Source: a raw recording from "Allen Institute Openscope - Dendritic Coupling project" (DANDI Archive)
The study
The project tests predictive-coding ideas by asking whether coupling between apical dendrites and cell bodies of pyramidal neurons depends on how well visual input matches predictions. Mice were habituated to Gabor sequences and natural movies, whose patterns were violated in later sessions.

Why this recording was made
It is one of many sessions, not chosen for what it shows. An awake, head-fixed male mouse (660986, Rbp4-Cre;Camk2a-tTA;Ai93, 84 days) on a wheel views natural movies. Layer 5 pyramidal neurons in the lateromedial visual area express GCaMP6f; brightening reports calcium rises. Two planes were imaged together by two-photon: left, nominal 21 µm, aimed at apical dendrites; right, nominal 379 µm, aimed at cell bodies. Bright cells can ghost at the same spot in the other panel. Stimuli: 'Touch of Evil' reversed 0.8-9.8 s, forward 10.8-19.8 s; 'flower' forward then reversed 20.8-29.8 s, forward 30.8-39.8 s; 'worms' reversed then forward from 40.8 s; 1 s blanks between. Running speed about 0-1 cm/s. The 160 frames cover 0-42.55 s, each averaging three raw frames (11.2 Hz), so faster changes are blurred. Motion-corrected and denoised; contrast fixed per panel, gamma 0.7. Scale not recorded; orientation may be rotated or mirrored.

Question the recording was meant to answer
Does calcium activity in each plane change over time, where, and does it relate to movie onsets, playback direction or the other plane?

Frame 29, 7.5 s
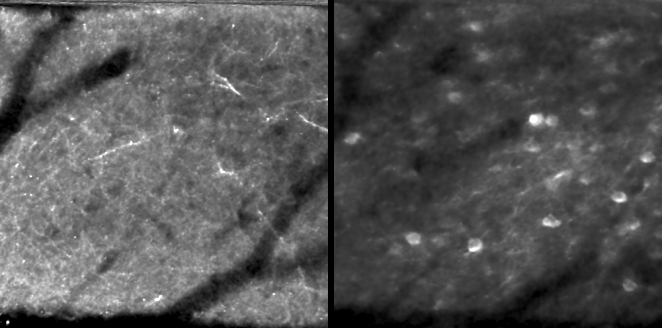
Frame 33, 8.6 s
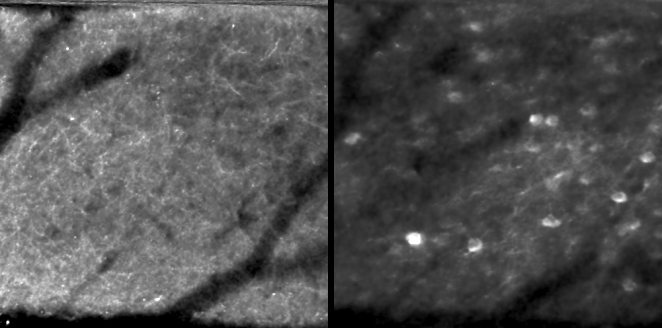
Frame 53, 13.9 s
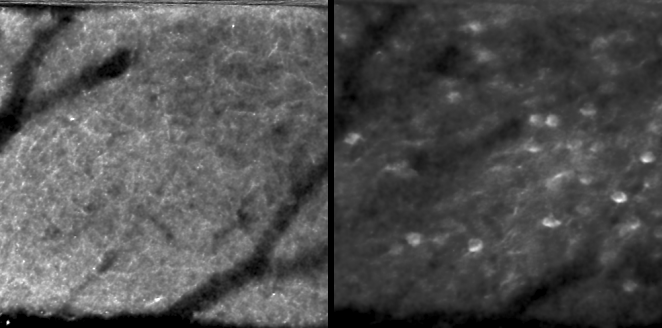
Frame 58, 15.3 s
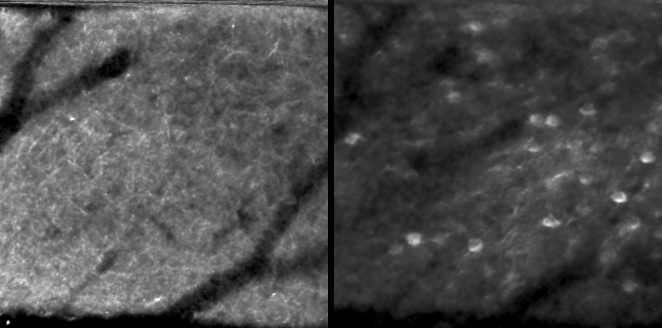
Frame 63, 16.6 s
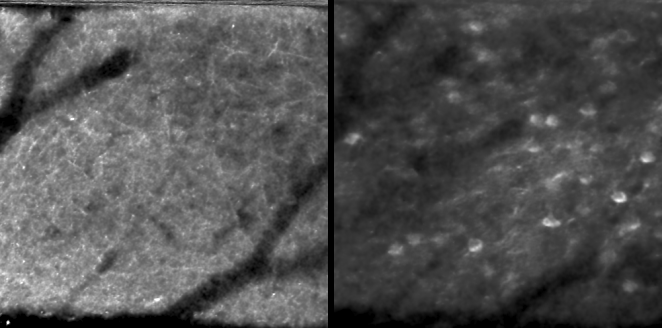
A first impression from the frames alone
One spatially scattered tuft pattern fires twice, about 19.5 s apart, in two different movies. Seen (frames and earlier notes): the separated branches that fill at 7.5-7.8 s during reversed 'Touch of Evil' fill again, almost branch for branch, at 27.0-27.3 s during 'flower'. The two somata that rose at 7.8 s do not rise the second time. Known: branches of one V1 layer 5 tuft usually rise together (PMC6974354, cited in the notes). Inference: this is one wide tuft, or a fixed group of tufts, whose owner is outside the soma plane. Repeats like this could group dendritic fragments into neurons, and they show that one coincidence can suggest the wrong soma.

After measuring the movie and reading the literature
One scattered dendrite pattern lights up twice
Nine of twelve scattered pieces of dendrite near the brain surface lit up together twice, about 19.5 seconds apart, while three pieces at one end did not clearly return and neither of the two cell bodies that lit up with the first event joined the second.

Two tests the claim needs could not be run: a sparse label or volume stack to show one owner, and the full session to show more than one repeat. One test came out partly against it: 3 of 12 pieces, all at lower right, do not clearly return.

The recurrence itself is real. The pieces were drawn from the first event alone, and 9 of 12 rise more at frames 102-103 than at any time outside the two events; pieces moved at random pass in 2 of 1,811 tries. The two maps correlate at 0.80, against at most 0.27 for shifted copies, and none of the other 196 event pairs in the clip comes close. They are a fork, a long straight length, a spot, a forked piece, right-edge branches and the upper part of a process running towards a vessel.

"Almost branch for branch" is therefore right for the core and too strong for the rest. Central pieces return at 0.9-1.2 of their first size, outer ones at about half, and the lower-right end at about one fifth. The fading along that process could be an event that spread less far. A second neuron is now the likelier reading for the far end: those pieces brighten around frame 17 more than the core does, and they rose later in the first event. Against this, the process looks continuous and the corner pattern partly returns (r 0.53). Two of the nine core pieces also show small rises alone, so a strictly fixed unit is not proved.

The soma claim holds: neither of the 2 cells that rose with event 1 rose with event 2, and one was active around 13-14 s without the tuft. No soma was detected rising at frames 102-104; three rise just after. One coincidence would have picked the wrong soma. That the owner lies outside the plane is untested, because weak somatic firing can be missed.

Could processing have made it? Averaging three frames blurs timing, and 6-9% of mask pixels are saturated, which affects sizes, not the repeat. No two of the 160 left-panel frames are identical. The thin plane explains why a tuft looks like fragments. The authors' denoising is unlikely to copy a pattern over 19.5 s, but the raw frames were not available to check.

Multi-piece recurrences appear in 3 of 5 other movies, from the same mouse and one other. This pattern was found in 0 of 2 other sessions of this mouse, whose planes match poorly.

The nearest known result is PMC6974354: tuft branches of one layer 5 cell rise together, with distal attenuation. Grouping fragments by shared activity is standard. What is left is one LM example; the full session would decide the far end.

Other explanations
1) Several tufts firing together (about 15% for the core): not excluded with two events; the small lone rises of 2 of 9 pieces are compatible with it. 2) A second neuron supplies the lower-right 3 of 12 pieces in event 1 (about 60%). For: those pieces fail the recurrence test, have their largest other rises outside both events (reaching 0.11 around frame 17 in one, while the core is at 0.03), and rise later in event 1 (frame 29/frame 30 about 0.5 against 0.7). Against: one apparently continuous process links them to the core, the corner still correlates at 0.53 in event 2, and outside the events they correlate at 0.73-0.83 with the core, though shared background could cause that. 3) Focus change or tilt causes the uneven sizes (under 5%): baseline contrast changes similarly in three regions (slopes 0.69-0.81). 4) Repeated frames, drift, ghost of a soma (under 1%): no two of 160 left-panel frames are identical (minimum RMS 0.006; 30 against 102, 0.044), drift 0.1 px. 5) Denoising copies the pattern (under 2%, inference; raw frames not available). 6) A coincident soma owns the tuft (under 5%): 0 of 2 rise in event 2.

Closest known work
Nearest: PMC6974354 (opened, passages). Same: whole-tuft events dominate V1 layer 5; siblings correlate at 0.92, another neuron's branch at 0.13; under 3% branch-specific; events 22% fewer in distal than proximal tuft, small ones attenuating most. Differs: ownership known from sparse label and reconstruction; V1 rather than LM. PMC11677229 (opened, passages): barrel cortex tufts segmented by spatiotemporal covariance into components that cross the plane at separate places, checked by volumetric imaging; same grouping idea. PMC10192216 (opened, passages): EXTRACT joins spatially discontinuous dendritic segments, and ROIs correlated above 0.8 could be merged. PMC10860604 (opened, passages): same practice. PMC13537764 (not opened; abstract seen in search): tuft and soma encoding differ in frontal cortex. Left as new: only this instance in LM, with two coincident somata ruled out by the repeat; no new principle.

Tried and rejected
Nulls: circular shift and all event pairs, shifted pieces and all-pairs duplicate check. Saturation (9% of mask pixels at display maximum in frame 30, 6% in 102, so the largest ratios are approximate), drift and regional focus change. A search for soma-plane pixels rising in both events gave a best joint z of 4.1 on the edges of two different cells; the random-window 95th percentile was 9.4, so it is uninformative and the event-by-event soma check was used. Cross-session matching with shifts and rotations failed; the scorer does find frames 102-103 of this clip at 0.79-0.83. Stimulus link rejected: events fall about 6.7 and 6.2 s into two different movies, n = 2.

